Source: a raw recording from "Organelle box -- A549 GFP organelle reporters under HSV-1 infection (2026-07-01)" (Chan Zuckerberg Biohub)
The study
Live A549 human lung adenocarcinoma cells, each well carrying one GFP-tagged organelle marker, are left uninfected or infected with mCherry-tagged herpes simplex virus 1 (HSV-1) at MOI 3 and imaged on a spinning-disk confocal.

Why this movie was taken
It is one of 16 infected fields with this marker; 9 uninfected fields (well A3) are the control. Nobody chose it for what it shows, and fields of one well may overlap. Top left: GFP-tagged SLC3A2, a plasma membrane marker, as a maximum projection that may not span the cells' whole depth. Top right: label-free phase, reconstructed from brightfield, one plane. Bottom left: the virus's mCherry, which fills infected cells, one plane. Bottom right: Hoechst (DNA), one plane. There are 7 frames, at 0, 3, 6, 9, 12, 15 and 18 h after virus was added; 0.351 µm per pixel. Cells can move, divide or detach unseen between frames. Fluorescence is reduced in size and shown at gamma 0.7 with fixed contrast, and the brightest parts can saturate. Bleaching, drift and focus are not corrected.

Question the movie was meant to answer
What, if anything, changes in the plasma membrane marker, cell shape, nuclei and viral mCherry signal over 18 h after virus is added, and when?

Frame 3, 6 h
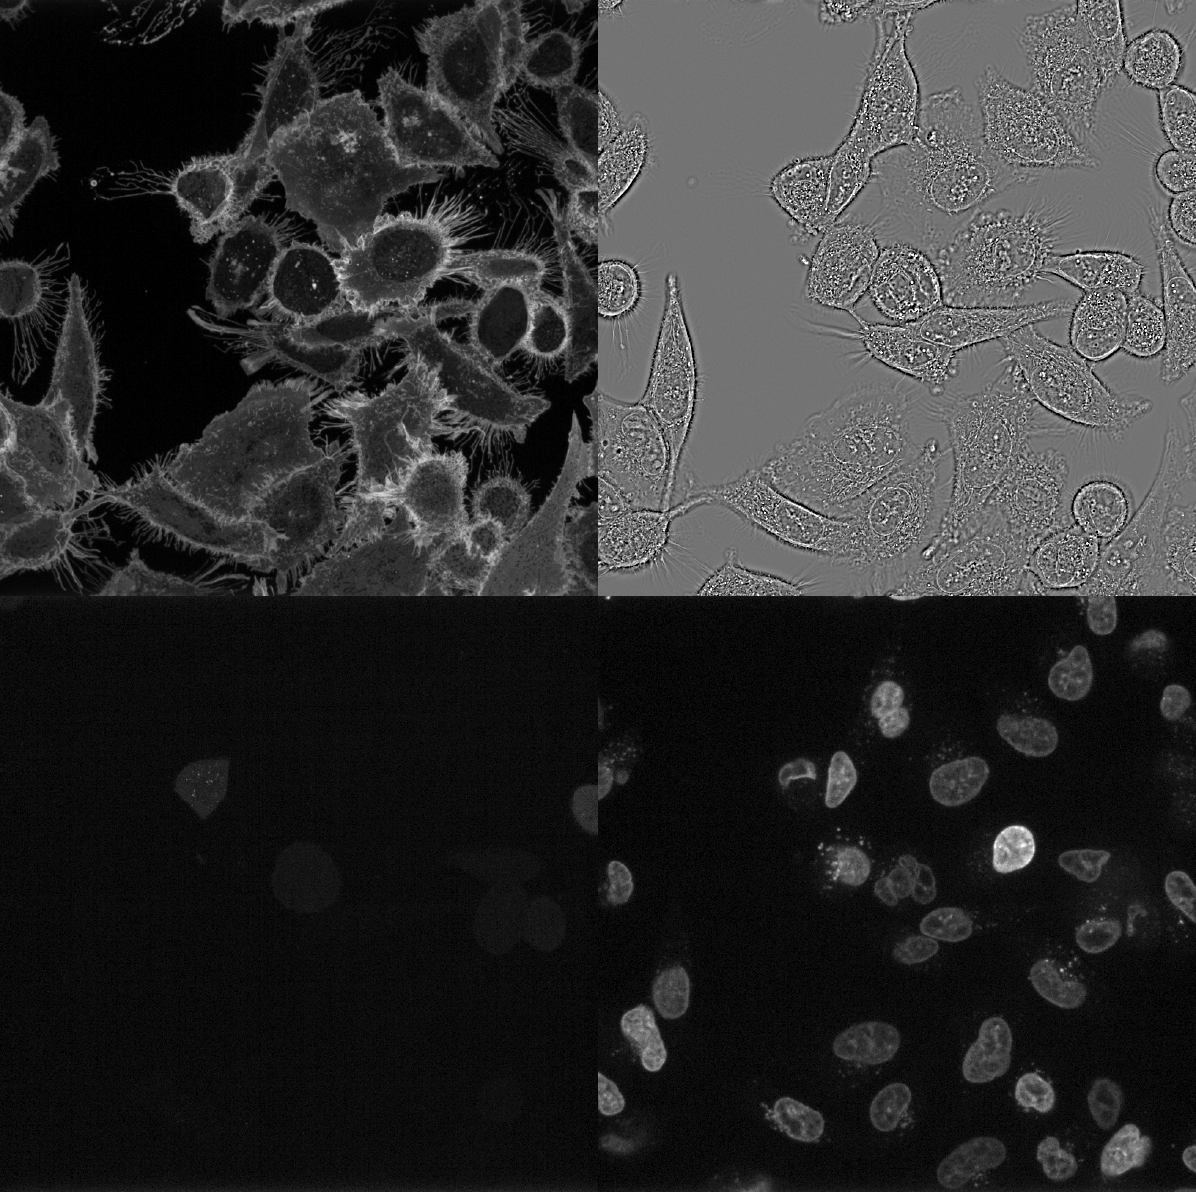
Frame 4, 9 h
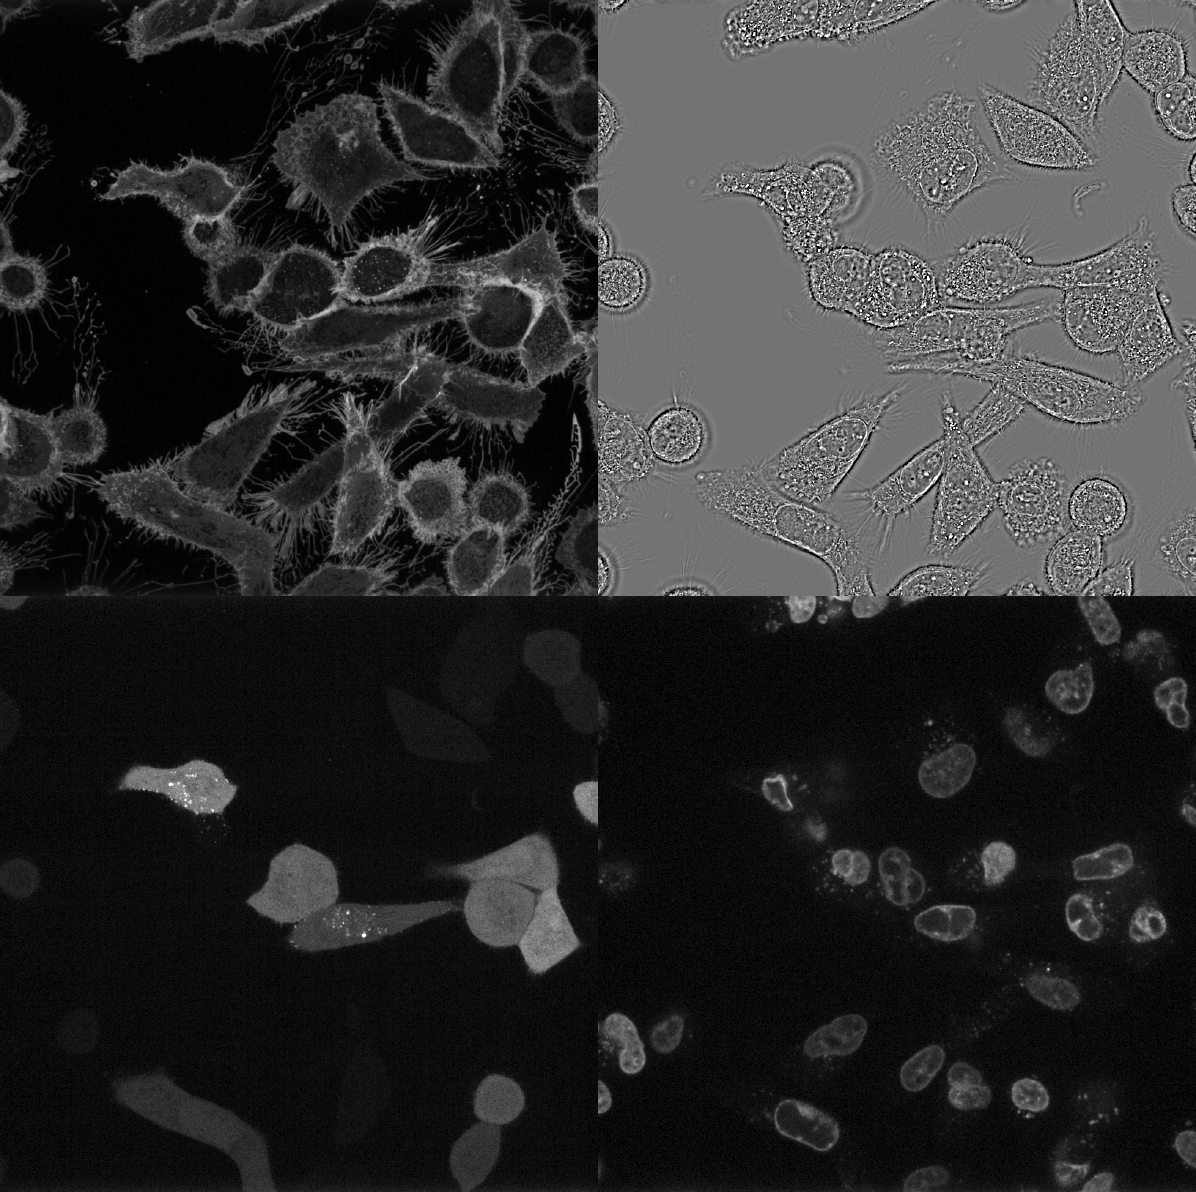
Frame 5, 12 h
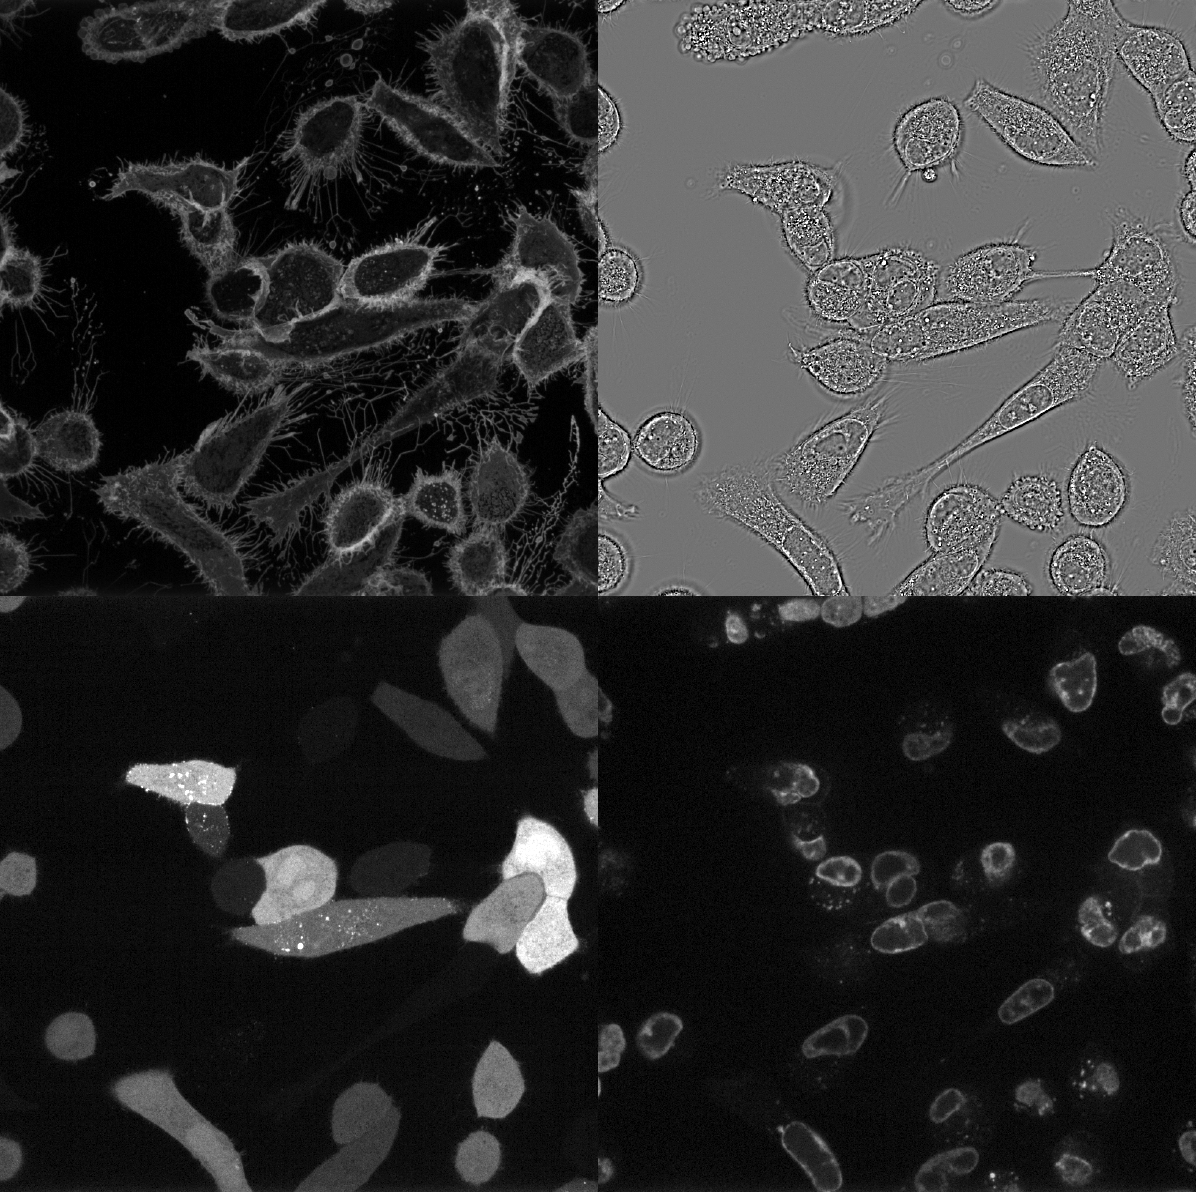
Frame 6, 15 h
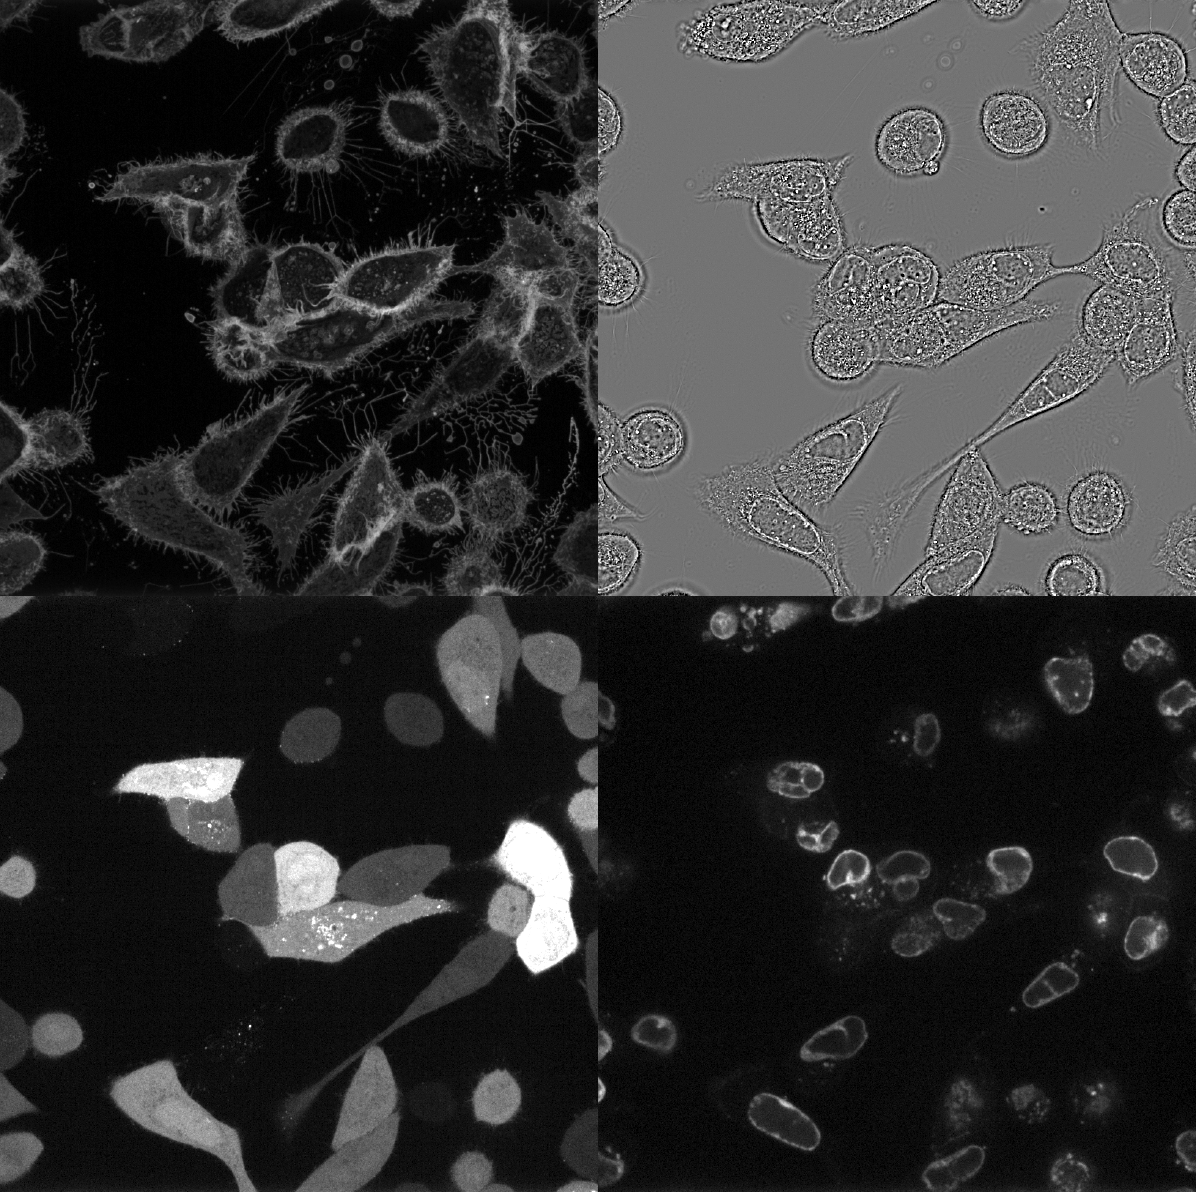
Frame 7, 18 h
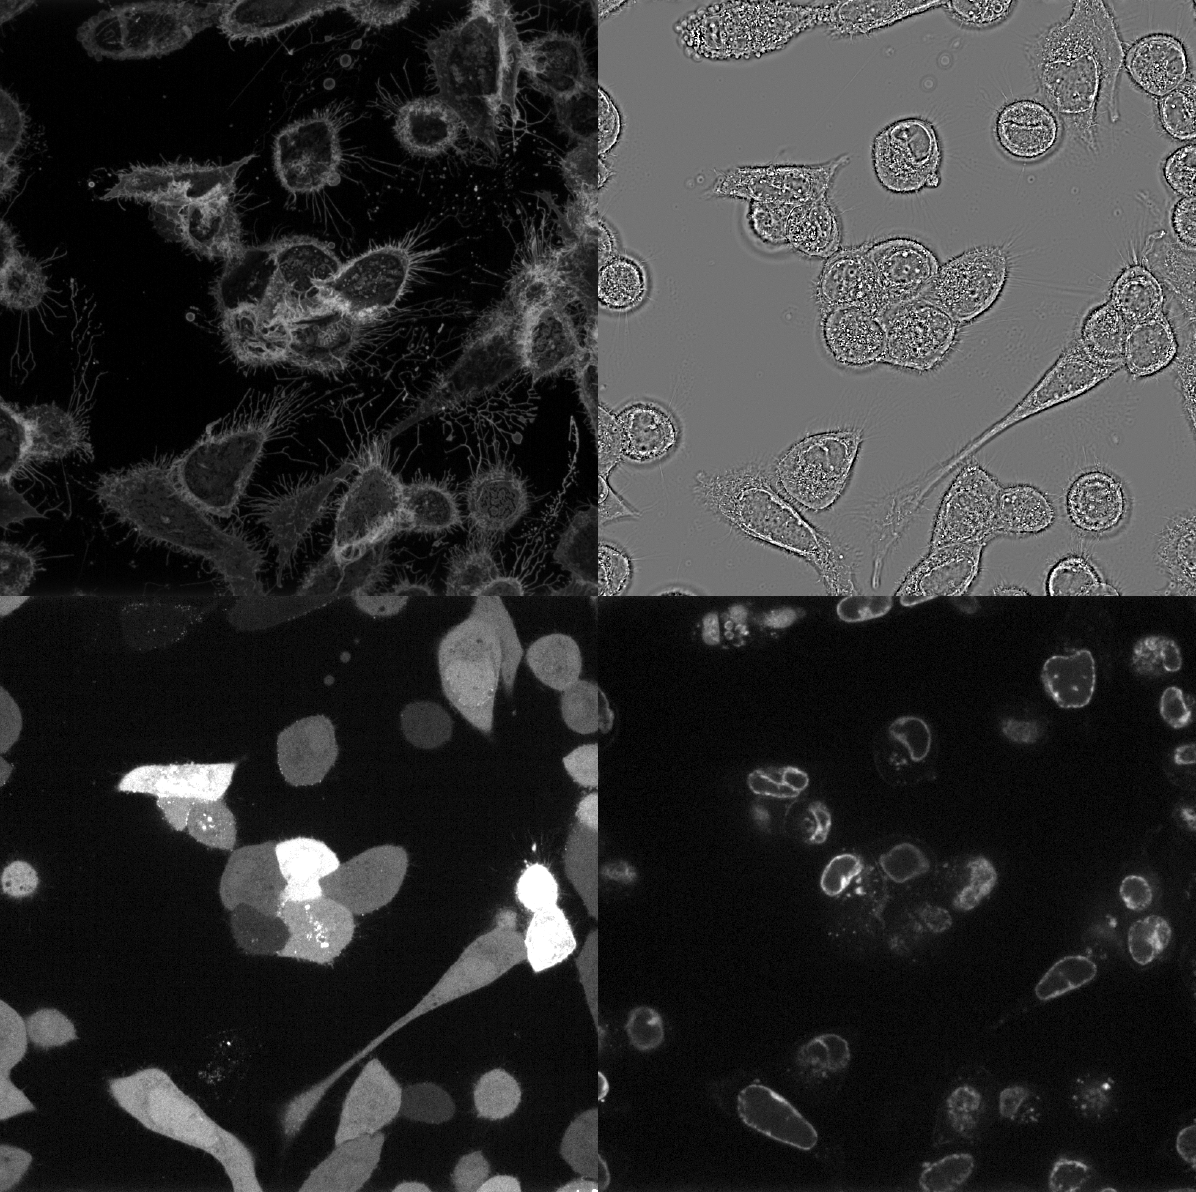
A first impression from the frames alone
MCherry appears as puncta before, or without, diffuse cytoplasmic signal in some cells. In the frames, faint puncta lie beside the open-edge cell at 9 h, where a dim cell with puncta is clear at 12 h and its diffuse signal rises by 15 h. The upper-border cell shows specks from 12 h and only weak diffuse signal by 18 h. The lower spread cell has a rimmed nucleus but only puncta to 18 h. The background says mCherry fills infected cells, so puncta as the first or only signal are unexplained. mCherry is known to resist lysosomal degradation, so puncta could be reporter cleared to lysosomes or material taken up from neighbours; they could also be virus-induced assemblies. Which of these applies is a guess.

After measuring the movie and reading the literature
Red viral puncta outshine faint diffuse reporter signal
In some HSV-1-infected lung cells the virus's red label shows mainly as small bright dots; six of eight cells measured clearly also had the expected even glow when the dots were first seen, while two had almost none.

The first reader saw mCherry as dots before, or without, the even signal expected to fill infected cells. In its general form that fails: 6 of 8 cells examined, including two of the reader's three, already had clear diffuse signal when puncta were first seen. The open-edge neighbour glows between its puncta at 9 h by more than halo from the bright cell beside it can give. The upper-border cell has diffuse signal at 12 h with only two specks at its edge.

The lower spread cell is the good case. It is blank at 9 h, then carries 11, 22 and 32 puncta at 12, 15 and 18 h. At least 9 px from any spot it stays only 0.9-1.2 grey levels above halo-matched empty area throughout, which could be true diffuse label, haze or small unresolved spots. Its Hoechst signal moves to the nuclear rim (core/rim 0.98 at 3 h, 0.27 at 15 h), by established knowledge a mark of HSV replication, so it is probably infected. One B10 cell behaves similarly over two frames.

The puncta themselves are real: 26 of 355 nucleus-frames of dim cells in four infected fields, all one well, against 0 of 383 in two uninfected fields. Uninfected cells have faint specks, mostly at 0-3 h.

Where they lie is only weakly informative. Puncta fall over nuclei 105 times in 180 against about 81 expected (ratio 1.30, bootstrap 1.06-1.53), but 4 of 26 nuclei are individually enriched, one is depleted, and the main movie pooled shows nothing. GFP membrane texture overlaps spots in several crops, Hoechst specks in one.

Cause is untested. I favour infection-dependent assemblies or aggregates of the label in weak or late expressers (45%), over lysosomal retention (25%) and material from neighbours (20%). The record does not say what mCherry is attached to.

Imaging limits: no projection or averaging was applied to mCherry, but it is one plane, so 'over the nucleus' is not 'inside', and diffuse or punctate signal outside the plane is missed. Reduction in size can dilute small spots; gamma 0.7 lifts dim signal and saturation clips bright spots, making the 70-82% share approximate. Three-hour gaps can hide order. None of this creates spots in infected wells only, but it could create apparent precedence.

Nearest opened paper: nuclear aggregates in VP26-tagged HSV-1 (PMC3432071). What is left as new is at most two puncta-dominated cells. Z-stacks every 10-15 min with LAMP1 and capsid labels and a known construct would decide.

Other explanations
1. Lysosomal or autophagic retention in the expressing cell, about 25%. For: mCherry keeps fluorescing in lysosomes (PMC3931630); juxtanuclear cluster in the lower cell at 18 h; in the open-edge cell at 12 h spots overlap Hoechst and GFP texture (shift-null p about 0 and 0.005; shape and bleed-through not excluded). GFP overlap is also p<0.05 in several other crops, including the lower cell at 15 and 18 h (0.036, about 0), which could mean membrane or endocytic structures. Against: Hoechst overlap is p>0.05 in the other nine crops; some nuclei are spot-enriched. Needed and impossible here: LAMP1/LC3.
2. Uptake or attachment of virions, particles or debris from neighbours, about 20%. For: peripheral puncta of the upper-border cell; both puncta-dominated cells lie near bright cells by 18 h; GFP overlap as above. Against as the general cause: punctate cells at 6 h without a bright neighbour; lower cell has an infected-type nucleus. Needed: co-culture with unlabelled virus.
3. Noise, autofluorescence or bleed-through, about 5%: faint control specks do not grow.
4. Mixtures, about 5%.
Detection effect (compatible with all): a compact spot crosses threshold before the same dye spread through a cell. It can explain apparent precedence, but not readily the lower cell's flat far-from-spot signal over 6 h.

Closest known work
Nearest: PMC3432071 (opened by passages): HSV-1 with fluorescent VP26 capsid fusions; some tags form nuclear aggregates, mRFP least, depending on tag, cell type and time. Same: fluorescent HSV-1 and puncta partly over nuclei. Differs: known capsid fusion; here the tag is unknown, a cell-filling signal dominates most cells, and nuclear position is only a modest tendency. Left as new: at most two cells with persistent puncta and almost no diffuse reporter.
PMC5671993 (opened by passages): mCherry-NLS reporter HSV-1 in Vero cells, onset differing by more than 3 h. Same: staggered onset. Differs: nuclear reporter; no match for puncta or foci in my search of it.
PMC6570482 (opened by passages): extreme cell-to-cell variation and abortive infection with ICP4-YFP HSV-1. Same: weak expressers. Differs: no puncta-dominated reporter in passages read.
PMC3931630 (opened by passages): mCherry persists in lysosomes. Same: basis of rival 1. Differs: no virus.
PMC8673650 (not opened; abstract only): live HSV-1 capsid tracking in nuclei with marginated chromatin.

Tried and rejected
First spot count and nucleus/ring count include shot noise in brighter cells; replaced by the dim-cell count with per-cell threshold. Halo from bright neighbours tested as the source of diffuse signal and rejected for the open-edge cell and four B10/B15 cells. An earlier reading that the lower cell's diffuse signal rises steadily (1.1, 2.2, 3.0) is withdrawn: away from spots it is flat. A strong nuclear claim is withdrawn: 4 of 26 individually enriched. Shift-null colocalisation uses small crops and many tests, so is weak both ways. One script failed on syntax and was rerun. Searches for HSV reporter puncta in lysosomes or uptake by neighbours gave nothing useful.

